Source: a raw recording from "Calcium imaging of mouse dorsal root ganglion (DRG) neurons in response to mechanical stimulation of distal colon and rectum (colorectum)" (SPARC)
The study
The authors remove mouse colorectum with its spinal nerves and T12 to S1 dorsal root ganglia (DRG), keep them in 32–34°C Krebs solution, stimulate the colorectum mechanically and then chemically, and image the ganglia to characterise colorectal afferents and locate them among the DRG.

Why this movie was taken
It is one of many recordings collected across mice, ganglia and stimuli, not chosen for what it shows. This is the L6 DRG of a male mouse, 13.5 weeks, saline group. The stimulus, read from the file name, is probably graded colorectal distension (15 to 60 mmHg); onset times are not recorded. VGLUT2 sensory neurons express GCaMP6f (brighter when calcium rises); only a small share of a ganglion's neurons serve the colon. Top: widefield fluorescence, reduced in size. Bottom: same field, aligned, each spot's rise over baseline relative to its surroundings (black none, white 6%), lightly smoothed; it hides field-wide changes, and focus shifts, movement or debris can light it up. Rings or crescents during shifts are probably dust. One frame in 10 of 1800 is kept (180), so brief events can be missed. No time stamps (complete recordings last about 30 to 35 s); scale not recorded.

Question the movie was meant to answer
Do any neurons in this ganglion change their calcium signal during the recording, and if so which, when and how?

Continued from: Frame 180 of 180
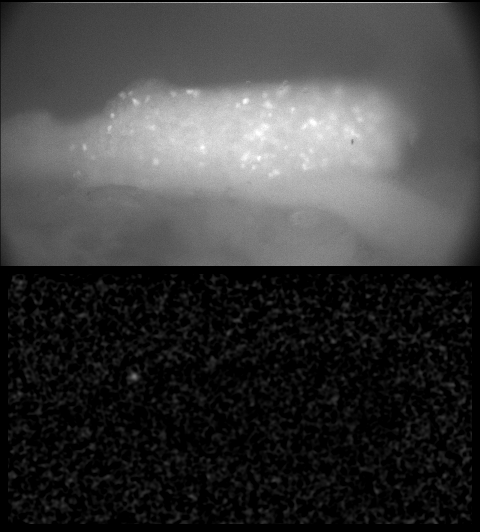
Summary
Mechanical stretch or other input makes sensory endings fire. Spikes reaching the soma admit calcium, GCaMP6f brightens, and clearance dims it. Times assume a complete recording of about 32 s.

Most somata stayed quiet. One lower-edge soma in the tapering half loaded from frame 10 (about 2 s), peaked near frames 15 to 23 and faded by about frame 46, and never fired again. A blunt-half soma fired four times: weakly at frames 24 to 39 (4 to 7 s), then strongly from frames 51 to 78 (9 to 14 s), 110 to 117 (20 to 21 s) and 127 to 156 (23 to 28 s). Its stops are 39 frames, about 7 s, apart. A mid-ganglion soma joined the last three bursts more weakly, as did a blurred patch, probably a deeper neuron. A sloping-margin neuron rose from about frame 85, was strongest to frame 120 and kept a weaker signal to about frame 170.

A third tapering-half soma, beside the margin neuron, rose from frame 147 and stopped with the last burst. Its slow neighbour strengthened from about frame 124 and stayed raised to the end; it is not the margin neuron, and frame 1 already shows it faintly, so slow drift or focus is not excluded. The ganglion shifted very slightly around frames 10 to 38 and from frame 48, and clearly at frames 107 to 116 and 126 to 156.

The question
Partly answered. Yes, a few neurons change their calcium signal. The blunt-half soma is clearest, with repeats that are plain in raw fluorescence. The first neuron (frames 10 to 46) is also convincing. The margin neuron, the mid-ganglion soma and the soma joining at frame 147 are probable, since each stays compact and fixed through or after a shift. The slow neighbour and blurred signals remain doubtful. The regular stops and roughly 5 s bursts match the 15, 30, 45 and 60 mmHg steps of 5 s used in an earlier version of this preparation [PMC6513768]. In another recording of this ganglion labelled as distension, a soma at the same place fires in three blocks ending 38 to 39 frames apart. The blunt-half neuron is therefore probably a colonic afferent answering distension, but with no pressure, onset times or target tracing this remains an inference.

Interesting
1. The blunt-half neuron's response is graded: weak and late in its first episode, stronger and prompt in the second, strongest in the last. Its abrupt stops suggest a slowly adapting ending released at each step. The third episode is late and short, as if the stretch reached threshold only when the ganglion shifted at frame 107. I am confident of the repeats, less so of the cause. The same soma also fires in a recording labelled mucosal shear, so it may sense both. Synchronised pressure and a period without stimulation would test this.

2. Its last two bursts build while the ganglion is displaced and end as it settles. Distension or contraction might both tug the nerves and excite the ending, or tugging might excite the axon directly. Tugging alone looks insufficient: the frame 51 burst came with hardly any shift, and in the shear-labelled recording a slow, sizeable displacement passed without the cell firing. Film the colorectum, block contraction with nicardipine, and pull the nerve gently.

3. The first neuron and the margin neuron do not follow the seven-second rhythm: one fires once, the other stays raised across the gap between blunt-half bursts. They may serve another target, fire spontaneously or clear calcium slowly. I am moderately confident their timing differs. Retrograde colonic tracing, soma recording and nerve block with tetrodotoxin or lidocaine would test this.

